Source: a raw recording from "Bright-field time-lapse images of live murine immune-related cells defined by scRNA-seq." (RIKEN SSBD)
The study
The depositors filmed single live mouse cells in bright field, then isolated each with an automated cell picker and profiled it by single-cell RNA sequencing, which gave its type. One set covers three cell lines (T cell, leukemia, hematopoietic progenitor); the other covers primary blood CD4+ T, CD8+ T and B cells.

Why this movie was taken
It is one of many single-cell recordings pairing label-free images with a sequencing-defined type, and was not chosen for any event. This cell was assigned to the hematopoietic progenitor line; the three lines were imaged as a mixture (inferred from the file name). Nikon Ti2-E inverted microscope, 20x objective, one focal plane, greyscale transmitted light: brightness is optical contrast and depends on focus, not a reporter. 30 frames, 1 min apart, 0 to 29 min. The field is a 32 x 32 µm crop, enlarged 4x (bicubic) from 100 x 100 px to 0.08 µm per pixel, with fixed linear contrast and no averaging. The crop appears to be re-centred on the cell in each frame (inferred), so travel across the dish cannot be read. No treatment, stimulus or control is recorded; medium, temperature and substrate are unknown.

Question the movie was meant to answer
What do the outline, size and internal bright-field texture of this cell look like over 29 min, and do they change?

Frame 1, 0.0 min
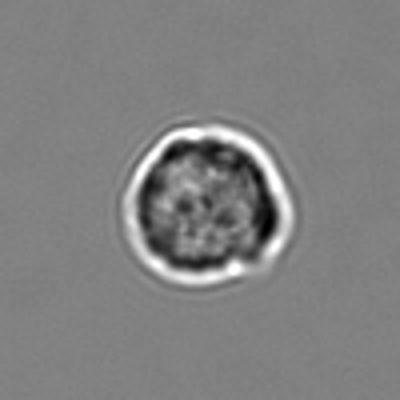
This is a single mouse hematopoietic progenitor cell, a suspension-type blood precursor kept close to round by tension in the actomyosin cortex beneath its membrane. In progenitors generally, a large nucleus with prominent nucleoli fills much of the cell, leaving a thin shell of cytoplasm packed with ribosomes and mitochondria. Local imbalance between cortical tension, membrane attachment and internal pressure can raise blebs or ruffles within a minute or so, whereas cell volume, set by ion and water balance and by growth, usually drifts more slowly. With no stimulus recorded, the movie probes this resting behaviour: how steady the outline, size and internal texture are over 29 min.

At the start the cell is intact, roughly 11 µm across inside its refractive rim and 13–14 µm to the outside of it, so its true diameter lies between. It is rounded but not a perfect sphere: one flank bulges, and the contour is notched beside a faint, low-contrast patch of margin, perhaps a small bleb or a ruffle lying partly out of focus. The interior is granular, with a few darker bodies near the centre that could be nucleoli or cytoplasmic organelles; without a label or a clear nuclear boundary I cannot tell. The cell shows no division furrow, elongated polarity or fragmentation, so it looks like a live, non-dividing cell with a mildly active surface.

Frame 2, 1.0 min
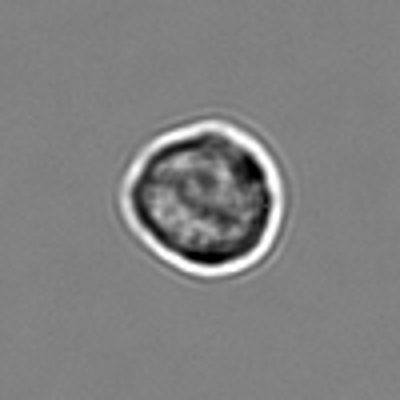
The progenitor has reshaped its surface within a minute, as expected if its cortex is remodelling. The notch and faint patch of margin are gone, leaving a continuous rim there, while the outline now has blunt corners on two other sides joined by flatter stretches. One reading is that actin reassembled under the protrusion and myosin pulled it back, as happens when blebs retract in other cells, while tension shifted elsewhere. If the cell is only loosely attached, though, rolling could have carried the protrusion out of the focal plane.

The outline has also shrunk: the area within the outer rim is about 9% smaller, and within the inner edge about 6% smaller. Losing the protrusion accounts for part of this. The rest could be a cell that stands taller, or a sharper focus, since the rim is brighter too, so water loss is not shown.

The interior also looks different: the separate dark bodies have given way to a curved dark band, and dense patches lie at new places beneath the edge. So broad a change fits rotation or a focus shift at least as well as organelle movement, and it weakens any attempt to follow the earlier bodies as nucleoli.

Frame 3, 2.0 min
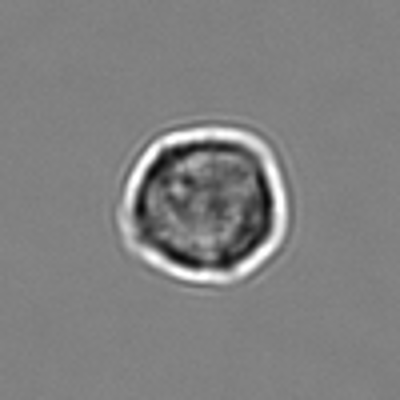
The progenitor keeps redistributing its surface, and its outline has widened back by about 8% in area, nearly to its starting size. So quick a fall and rise over two minutes suits changing height, tilt or focus better than water leaving and returning. The blunt peak of a minute ago has flattened into a broad arc, while low on one flank the margin now bulges slightly, with a fainter rim and a shallow notch beside it. Another corner has sharpened along the underside, leaving a several-sided outline. Bulges that come and go at different sites within a minute suit a cortex whose actin and myosin are turning over locally, so that membrane yields where the cortex is weak or actin pushes. The faint margin resembles the one at the start and could be a small bleb or a ruffle, but one frame cannot separate them.

Inside, the curved band is no longer recognisable, and a small cluster of dark granules around a bright spot, probably vesicles or other organelles, lies off-centre. The two heavy patches beneath the edge have given way to a thinner, more even dark border. Rolling or refocusing therefore remains a strong alternative for both texture and outline.

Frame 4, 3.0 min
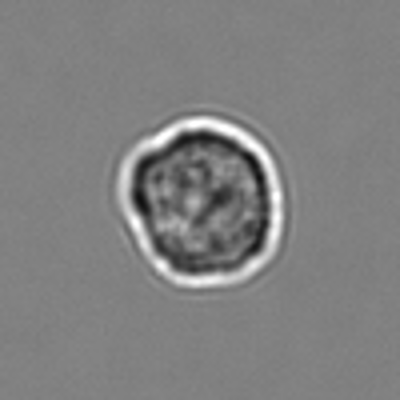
The progenitor now carries a broader lobe on the flank that bulged a minute ago, set off from the neighbouring arc by a shallow notch, while the margin below it has straightened. The lobe sits further round the cell than the earlier bulge. It could be that bulge enlarged and shifted as cytoplasm pushed into a weak stretch of cortex, or a new protrusion beside one that retracted. The dark border continues into the lobe, so it looks like part of the cell body rather than a thin ruffle.

A bright spot ringed by dark granules also appears displaced in the same rotational sense, which would suit a partial turn of the whole cell, although the match is tentative and rotation alone would not widen the lobe. A dark, elongated body now crosses near the centre, perhaps a nucleolus, nuclear fold or organelle cluster brought into focus. The cell is slightly longer in one direction, but the shape change and rim uncertainty prevent me from reading this as swelling.

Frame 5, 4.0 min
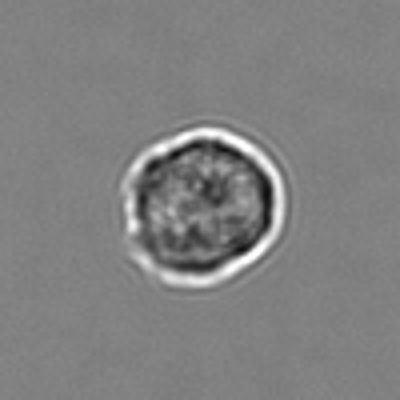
The progenitor has largely drawn its lobe back into the cell body within a minute: the notch that set the lobe off is now almost flat. Below it, on the same flank, the margin has become irregular, with a short bright stretch between two faint gaps in the rim. Probably the cortex contracted and re-formed around the lobe while small blebs or ruffles rose beside it, tilting the edge or lifting it out of the focal plane. The rim stays crisp around the rest of the cell, so a uniform focus shift does not explain this, though local tilt or rolling could. The gaps need not mean rupture, since the interior keeps its granular contrast.

The opposite lower flank has straightened. The elongated central body is no longer recognisable, and a compact dark cluster lies near its former upper end, which weakens any reading of it as a stable nucleolus. The cell is slightly shorter, consistent with reshaping rather than demonstrated volume loss.

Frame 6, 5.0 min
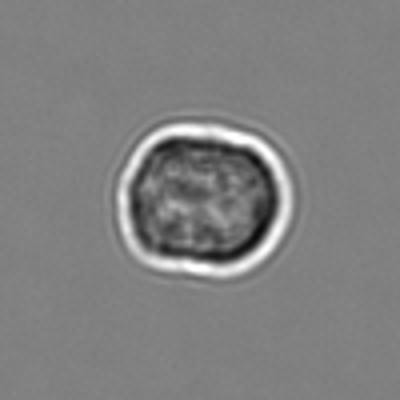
The progenitor has sealed the irregular flank into a smooth, continuous margin and become a blunt oval, about 14.2 by 12.3 µm across the outer rim. It was already slightly longer along the same oblique axis a minute ago, at about 13.7 by 12.4 µm, so it lengthened without clearly narrowing, and its projected area rose by about 6–7%. Part of that is margin regained where the ragged flank had been hard to trace, and a slightly flatter cell or the thicker rim, which a small focus change could cause, may supply the rest. Redistribution of cytoplasm under uneven cortical tension therefore explains the change at least as well as swelling. The quick return of an unbroken edge supports the earlier view that the gaps were not rupture: probably small protrusions were retracted, or the cell tilted.

Shallow dips now lie on the two long sides, offset from each other. They could be locally stiffer or more contractile cortex; they are too slight, with no separated chromosomes visible, to call a cleavage furrow. The compact dark cluster has given way to a broader, softer patch near the centre, again compatible with rolling or refocusing.

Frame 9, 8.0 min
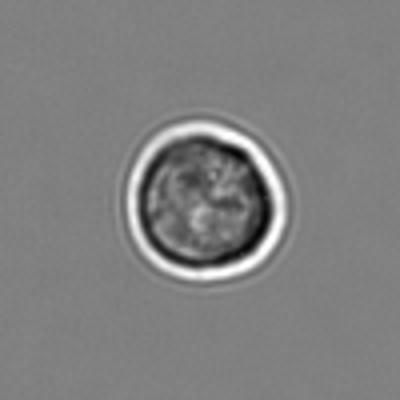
The progenitor has rounded up: it first stretched further, to about 14.5 by 11.9 µm at 6 min and tapering toward one end, then shortened over the next two minutes to a nearly circular outline about 13 µm across the outer rim. Probably cortical tension became more even and drew the ends in. Its projected area is about 8% smaller than at 5 min, which a rounder cell standing taller, tilt or focus could account for without water loss.

Rounding was not uniform. A faint stretch of margin beside a notch appeared on the lower flank at 6 min, and a blunt corner stood on the opposite lower flank at 7 min; both are now smoothed away. The upper flank away from them keeps a flattened side with a shallow dip. The paired dips of 5 min did not deepen, which supports reading them as passing surface deformation rather than a furrow.

Inside, a soft dark patch above two paler ones kept nearly the same place from 5 to 7 min. The cell therefore probably held its orientation, turning by no more than about 10° per minute in the plane, while it stretched and began to shorten, so those shape changes look like real deformation rather than rolling. By 8 min that pattern has given way to a short dark bar and a fine bright arc beneath the edge. They could be organelles or part of the nuclear boundary, but a turn or refocusing could equally have revealed them.

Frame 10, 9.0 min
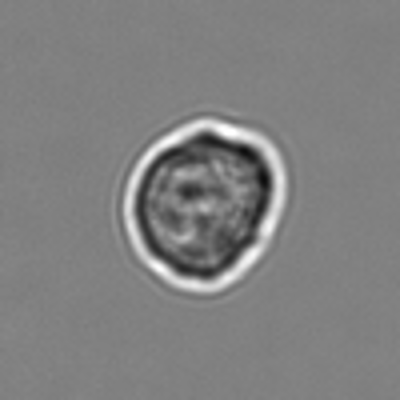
The progenitor has lost its round shape within a minute, so the rounding at 8 min was a brief phase rather than a settled state. It lengthened from about 12.8 to 14 µm across the outer rim while hardly widening, and now has a blunt peak at one end, a more rounded corner at the other and shallow hollows between. Pressure behind an evenly tense cortex would make smooth, convex bulges. Angular ridges with hollow shoulders more probably reflect actin pushing locally or cortex contracting in patches, so bleb-like inflation alone fits poorly here. The deepest hollow, on the lower flank, interrupts the dark border, but has no matching partner opposite and is not evidence of a furrow.

Projected area rose by several percent, though slight flattening, tilt or refocusing could do that without water uptake.

Inside, the dark bar has gone and a compact dark body stands out near the centre. It may be the softer patch seen nearby at 8 min, but its identity remains uncertain.

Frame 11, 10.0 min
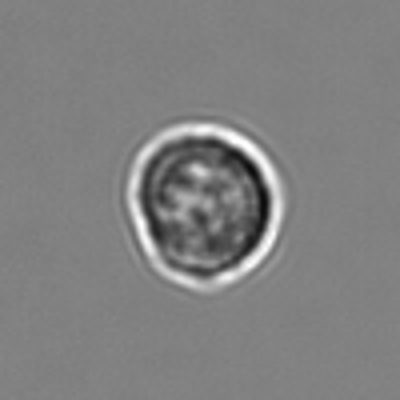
The progenitor has drawn in its peaked upper end and filled out the hollow on its lower flank within a minute, replacing both with smooth convex arcs. Probably the actin or contractile patches holding those ridges were dismantled and more even cortical tension pulled the surface back, although a turn of the cell could also have hidden them. The recovery is partial: the opposite end keeps a blunt point with a fainter rim, and the flank beside it has straightened.

The cell shrank along both axes, to about 13.4 by 12.3 µm across the outer rim, returning projected area to near its 8 min value. Such a quick rise and fall suits changing height, tilt or focus better than water entering and leaving.

The compact dark body is replaced by scattered smaller patches and a bright spot, so it still cannot be followed as a nucleolus. A fine arc parallel to the margin could be the nuclear edge, or merely a diffraction fringe.

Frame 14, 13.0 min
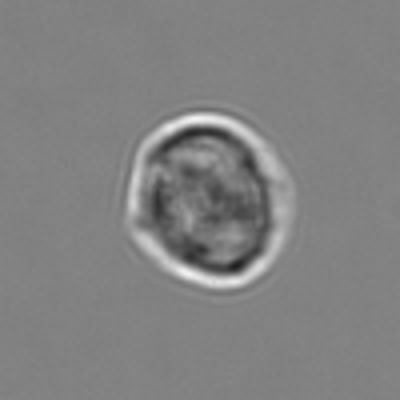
The progenitor has raised a broad, faint crescent of margin along one flank, about 1–2 µm deep, while the opposite flank has pulled into a blunt corner. The change built up over three minutes: the first flank straightened and its rim faded at 11 min, the outline became many-sided at 12 min, and the crescent widened by 13 min. Unlike the lobe at 3 min, this one lies outside a dark border that stays nearly continuous, and it lacks granules. That suits a thin actin-driven ruffle, or a shallow bleb of cytosol lifting membrane off the cortex. Single blebs in other cells usually finish expanding within 10–30 s (PMC4632591), so the slow build-up, breadth and low contrast probably favour a ruffle or a succession of protrusions.

Focus or height is a serious alternative. From 11 to 13 min the fine contrast inside fell to about half its 10 min value, and the rim dimmed on both flanks while staying bright above and below. The cell may have lifted, tilted or widened out of the focal plane, which would make its edge look broader and fainter.

At the opposite corner the dark border is interrupted, and a dark streak lies just inside the neighbouring straight edge. The cell now spans about 14.5 by 13.2 µm, but counting the thin crescent inflates its projected area, so this is not evidence of swelling. With the interior softened, no body can be traced.

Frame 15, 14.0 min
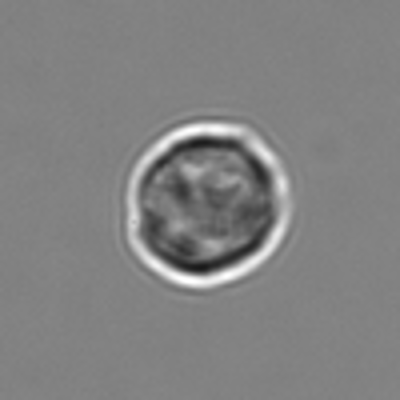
The progenitor has lost its broad, faint crescent within a minute, although the crescent took about three to build, and its edge there is again a narrow rim, though still dimmer than above or below. A ruffle whose actin disassembled could vanish this fast, and so might a bleb whose membrane was drawn back by a re-formed cortex, which in other cells takes 1–2 min (PMC4632591). The outer edge on that flank moved in only slightly, however, so the cell body may also have filled the space. The rim brightened around most of the cell and the interior regained some fine contrast, so a partial return to focus contributed.

The opposite corner has blunted to a small notch, while a new corner with a shallow dip beside it stands on the upper flank. Cortical tension therefore probably remains uneven as the cell rounds. It now spans about 13.9 by 13.0 µm, within its earlier range, so losing the thin crescent and drawing in the long axis explain the smaller outline without demonstrated volume loss.

The dark border is thicker above and below, and a dark patch near the lower flank may persist; the central bodies still cannot be matched.

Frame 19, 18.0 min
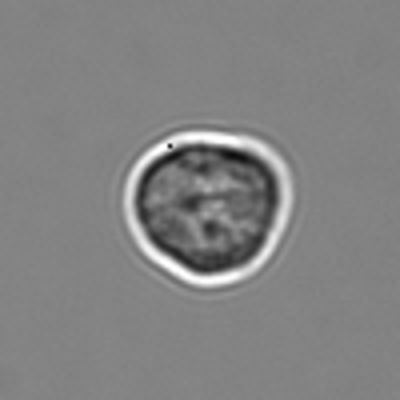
The progenitor has passed through another burst of surface activity and now has a smooth, rounded triangular outline, probably as cortical tension closed weak patches one after another. At 15 min a faint bulge beside a notch rose on the lower flank. At 16 min that flank was still indented, with breaks in its dark border, while a broad faint crescent, already hinted at by a dim rim at 15 min, lay along the opposite upper flank. By 17 min both had gone, leaving a tilted oval. Each could be a ruffle or shallow bleb, but faint margins on opposite sides would also fit a rocking cell. Fine interior contrast was low at 15 min and has recovered by 18 min, so the cell was probably partly out of focus while these faint margins were visible.

The margin is now unbroken, with a blunt underside point beside a shallow hollow, suggesting tension is still uneven. The outline grew by about 4% at 15 and 16 min, when it was nearly as wide as long, then shrank by about 8% to roughly 13.8 by 12.6 µm. The faint margins and focus could account for that without a change in volume. A dark streak and compact spots have replaced the bright V and paired patches of 17 min, so no organelle can be followed. The black dot in the rim is probably a saturated pixel, not a granule.

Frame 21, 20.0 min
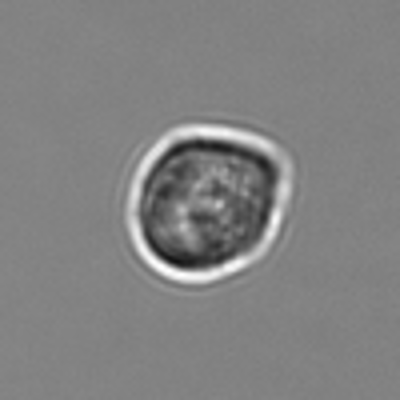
The progenitor's surface was still active, so the smooth margin at 18 min was another brief pause. At 19 min the cell narrowed into a blunt dome at its upper end and raised a small, faint bulge on one flank, ending in a sharp step in the rim. By 20 min the dome had broadened and the step was gone, but the cell now has a blunt corner with a faint rim farther up that flank and a shallow hollow below it. The bulge may have widened and shifted along the edge as cortex re-formed behind it, or it may have retracted while new actin pushed beside it; a turn of the cell could also move it.

The corner stretches the cell to about 14.4 µm, against 12.5 µm across, yet its projected area has stayed within about 1% since 18 min, again suggesting reshaping at nearly constant size. The interior now shows many fine bright and dark granules, probably vesicles or mitochondria. The bright pair of spots at 19 min cannot be matched, so refocusing or rotation remains as likely as organelle transport.

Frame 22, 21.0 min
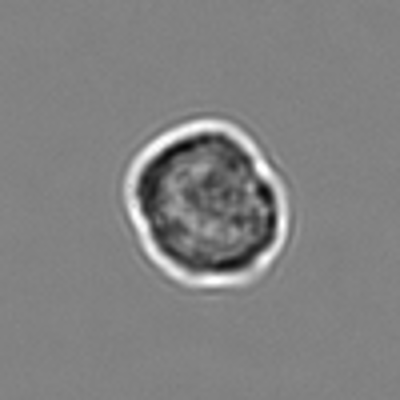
The progenitor has drawn in its faint upper corner by about 1.4 µm within a minute and filled out the flank below, where a shallow hollow lay. Probably cortex contracted or re-formed at the corner while cytoplasm pushed into weaker cortex beside it. The result is a low, rounded lobe set off by a sharp notch. Dark patches beneath the rim run into the lobe, so, like the one at 3 min, it looks like cell body rather than a thin ruffle. A partial turn could also have carried the corner round the cell, but would not by itself make a notch along an edge that was nearly straight.

The opposite flank has only a slight dent, so the notch is not evidence of a furrow. The cell now measures about 13.9 by 12.3 µm along its longest and shortest axes, with projected area up by only about 2%, again fitting reshaping without demonstrated volume change. The fine bright granules have given way to softer mottling, which refocusing or rotation could explain as well as organelle movement.

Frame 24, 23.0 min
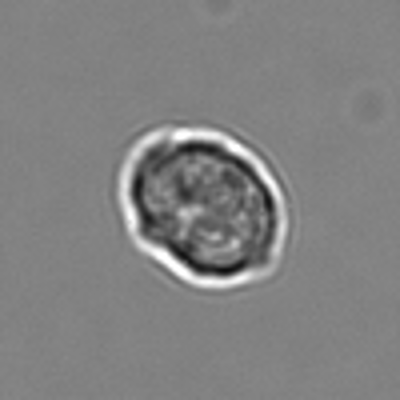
The progenitor has stretched to its longest so far, about 15.1 by 11.8 µm, by smoothing one flank, folding the opposite one and raising protrusions at both ends. The upper-flank notch stayed in place but became shallower at 22 min, and was gone by 23 min. Probably cortex re-formed there as the lobe merged back into the cell body. Meanwhile the lower flank, straight at 21 min, buckled into two small dents around a low bulge, which by 23 min had become one broad hollow.

In the last minute, a rounded shoulder formed at the upper end beyond a sharp step in the rim, and a faint-edged corner formed at the lower end. Local actin pushing or blebbing could make either. The long axis grew by about a micrometre in that minute while the waist narrowed by half as much, leaving projected area within about 1%. Cytoplasm squeezed from the drawn-in flanks toward the ends would do this without swelling.

A dark body above a bright patch keeps nearly the same place from 22 to 23 min. If it is the same structure, much rolling is unlikely in that minute, favouring real deformation. Its identity remains unknown.

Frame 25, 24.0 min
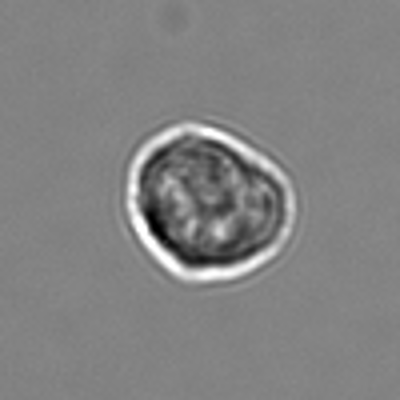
The progenitor has shortened from about 15.1 to 14.0 µm within a minute, drawing in both end protrusions while a broad, rounded lobe forms on the upper side of one end. The stepped shoulder has become a blunt peak, the faint-edged lower corner has receded by about 1 µm into a smooth arc, and the lower-flank hollow has filled out to a nearly straight edge. Probably cortex re-formed or contracted at the protrusions while displaced cytoplasm filled the hollow and pushed out the lobe. Alternatively, the lower corner widened and shifted along the edge.

The dark border bends inward at a shallow dip, then continues around the lobe, which holds granules, so it looks like cell body rather than a thin ruffle. With no matching dip opposite, this is not evidence of a furrow.

The cell is now about 12.1 µm across its short axis and its projected area is only about 4% smaller, so no volume change is shown. The dark body above a bright patch can no longer be matched, so its brief persistence does not exclude rolling or refocusing over this minute.

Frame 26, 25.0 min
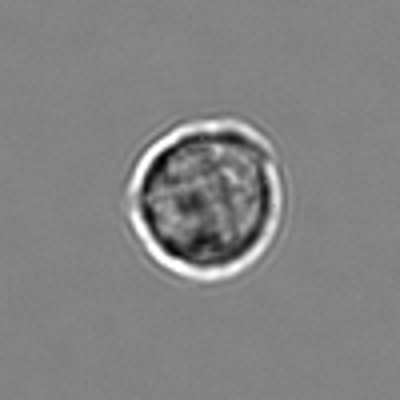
The progenitor has pulled its broad lobe back into the cell body within a minute, by about 1 µm, and is close to round again. Probably cortex re-formed and contracted around the lobe, returning its cytoplasm to the main body, while more even tension smoothed the peak and the angular lower flank.

Tension is not fully even: a low shoulder has risen by about 1 µm above the former lobe, where a shallow dip lay a minute ago. It ends in a sharp step, where the dark border runs out through a break in the rim. Like the steps at 19 and 23 min, this could mark a small bulge or membrane fold overlapping the flank, and here it looks newly raised rather than left from the lobe. The rim also fades briefly on the opposite flank, perhaps through local tilt.

The cell now measures about 13.3 by 12.3 µm, and its projected area, about 5% down in a minute, is about as small as at 1 min. This could reflect greater height as it rounds, without water loss. A dark body off-centre and a dark cluster near the lower edge cannot be matched to earlier structures, so rotation or refocusing remains possible.

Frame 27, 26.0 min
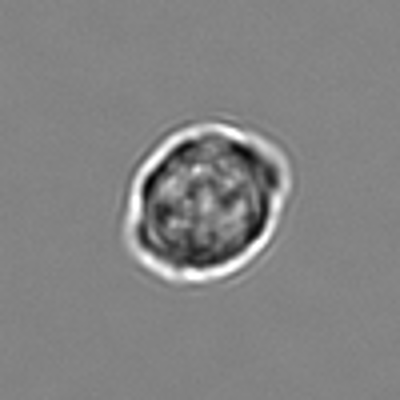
The progenitor has left its near-round state within a minute by raising bulges on two nearly opposite flanks, stretching to about 14.6 by 11.7 µm. The larger one lies where the rim broke into a sharp step at 25 min, so that step was probably the start of this protrusion. Its rounded, faint rim encloses a dark pocket, while a fine inner border continues beneath it. That arrangement suits a shallow bleb, with cytosol lifting membrane off the cortex, although an overlapping ruffle would look similar. The smaller bulge sits below a new shallow hollow near the earlier rim fade, perhaps where cortex has weakened beside a contracting patch.

Fine arcs run inside both bulges, and the one beneath the larger bulge does not follow its outline. They could be opposite edges of the nucleus, though diffraction remains possible.

The cell lengthened between the bulges while narrowing across them, and its projected area rose by only about 4%, so swelling is not shown. The previous dark bodies cannot be matched.

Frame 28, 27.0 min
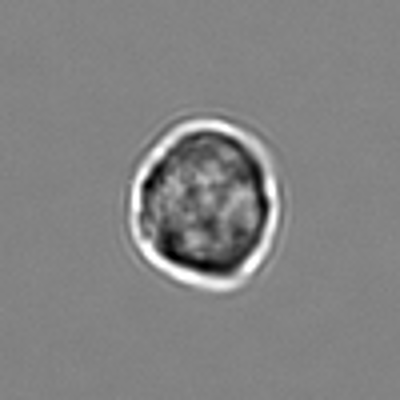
The progenitor has drawn in both bulges within a minute and lengthened roughly at right angles to the line between them, becoming a blunt egg with a corner on its underside. Probably cortex re-formed and contracted beneath the raised membrane, pushing cytoplasm toward the ends. The larger bulge's dark pocket and separate inner border are gone, leaving only a slight outward kink in the dark border farther down that flank. Such quick, smooth recovery suits bleb retraction, though a ruffle folding back or a partial turn could look similar.

The fine arcs vanished with the bulges. This weakens my reading of them as nuclear edges; they may have been cortex left beneath lifted membrane, or diffraction. At the smaller bulge's site, the dark border is now patchy and the rim juts inward, perhaps a remaining membrane fold.

The cell spans about 11.9 by 14.0 µm, so narrowing offsets lengthening and no volume change is shown. A thick dark band now lines the underside, perhaps because that edge is steeper or tilted, and the central texture still cannot be matched.

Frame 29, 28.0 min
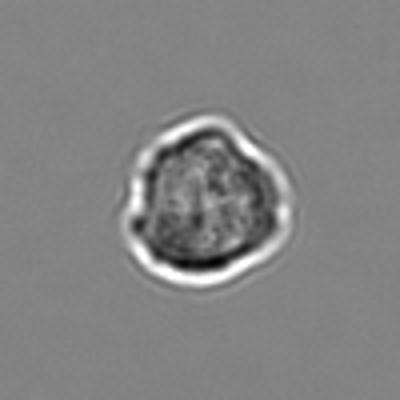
The progenitor has raised bulges again on the two sides that protruded at 26 min, so the recovery at 27 min was only a pause. The broader lobe grew where the dark border kinked outward a minute ago. It overlaps the site of the larger 26 min bulge but is centred about 5 µm farther down that flank, so it is not simply the same patch reopening. Its rim is faint, and a separate dark arc remains inside it, as expected if cytosol lifted membrane off cortex that stayed behind. That favours a shallow bleb and cortex over nucleus for the inner arc, though a ruffle or diffraction is possible. Opposite, a small bulge enclosing a dark pocket sits near the inward-jutting rim of 27 min and within the span of the earlier small bulge, perhaps that fold reopening. Cortex on both sides may have stayed weak or poorly attached, with the weakest stretch shifting; a partial turn of the cell could also have moved the sites.

Between them, the upper end has narrowed to a blunt peak with a hollow shoulder, and the underside corner has rounded off. Projected area rose by about 8%, but the angular outline and thin bulges prevent me from reading this as swelling. The thick underside band persists, yet the finer central mottling cannot be matched, so partial turning or refocusing remains possible.

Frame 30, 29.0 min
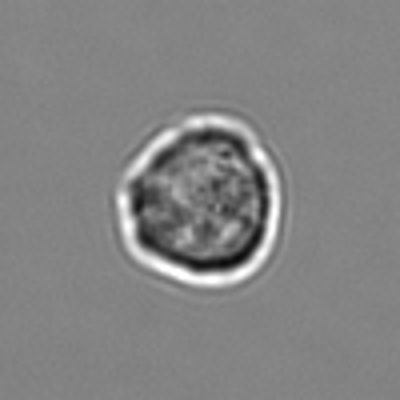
The progenitor has drawn its broad lobe back within a minute, leaving a smooth, crisp edge whose dark border lies close to where the separate inner arc ran at 28 min. That is what a bleb would show as its membrane returned to cortex that had stayed behind, though refocusing or a partial turn could also merge the two edges. On the opposite flank, the small bulge has become a blunt corner about 2 µm farther up, with a dark patch inside. It may have widened and shifted, or retracted as a neighbour rose. The peak has rounded into a low cap between a step in the rim and a shallow notch, probably a new bulge.

The cell spans about 12.9 by 13.5 µm. Over 29 min it thus kept reshaping, with brief near-round pauses but no demonstrated volume trend, division or fragmentation. Its granular texture changed repeatedly without a lasting direction, and one focal plane cannot separate organelle movement from turning or refocusing.

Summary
This mouse hematopoietic progenitor kept remodelling its surface for 29 min without dividing, fragmenting or adopting a lasting polarity. In cells of this kind, an actomyosin cortex under the membrane resists internal pressure. Where it weakens, blebs or lobes can rise; actin growth can push out ruffles; and re-formed, contracting cortex can pull either back. This cell probably did some of each. Three other progenitors of the same dataset also reshaped from minute to minute, so this restlessness is not peculiar to this cell.

It raised a lobe at 3 min and mostly withdrew it by 4 min. It was oval at 5 and 6 min, nearly round at 8 min and angular at 9 min. A broad, faint crescent built up by 13 min and was lost by 14 min, and another showed around 16 min, both while the cell was partly out of focus. A lobe at 21 min merged back; the cell then stretched to its longest at 23 min, and a lobe at 24 min was withdrawn by 25 min. Bulges rose at 26 min, withdrew at 27 min and rose again on the same two sides at 28 min; the broader one had withdrawn by 29 min. The mechanism is inferred, because neither actin, myosin nor membrane was labelled. Blebs in other cells expand in 10–30 s and retract in 1–2 min (PMC4632591), so one frame a minute can miss part of a cycle.

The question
The movie answers the outline question clearly, the size question partly and the texture question poorly. The outline was a rounded, irregular contour that changed nearly every minute, from almost circular (8 min) to about 15.1 by 11.8 µm (23 min). Projected area fluctuated by about 4% (standard deviation) and by up to 9% between successive frames, with no trend over 29 min. Volume cannot be read because height is unknown and the rim varies with focus. The interior stayed granular with a dark border. Its fine contrast softened from about 11 to 17 min and then recovered, probably through focus or height. Its spots and bands otherwise changed from frame to frame, except from 5 to 7 min, when one pattern stayed in place. Organelle movement cannot in general be separated from turning or refocusing.

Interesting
1. Bulges rose on the same two sides at 26 and 28 min. The cortex there may have stayed weak or poorly attached, but the larger bulge returned about 5 µm away, so the weak stretch may have shifted or the cell turned. Confidence is low: only one repeat was seen. Membrane and F-actin labels, filmed every few seconds in three dimensions, would test whether blebs reopen at the same cortical sites.

2. Protrusions seemed to come in two forms: granular lobes continuous with the body (3, 21 and 24 min) and faint, granule-free crescents (13 and 16 min). These could be displaced cytoplasm versus ruffles or shallow blebs. Confidence is low, because both crescents fall in the softened stretch and may be partly edge out of focus. A focal stack with actin and membrane labels, then inhibiting Arp2/3 or myosin II separately, would help distinguish them.

3. From 5 to 7 min the internal pattern kept its place, turning by no more than about 10° per minute, while the cell stretched and began to shorten. That is the best evidence that some shape changes are real deformation rather than rolling. Confidence is moderate for those two minutes only. A nuclear label filmed every few seconds would show how often the cell turns.

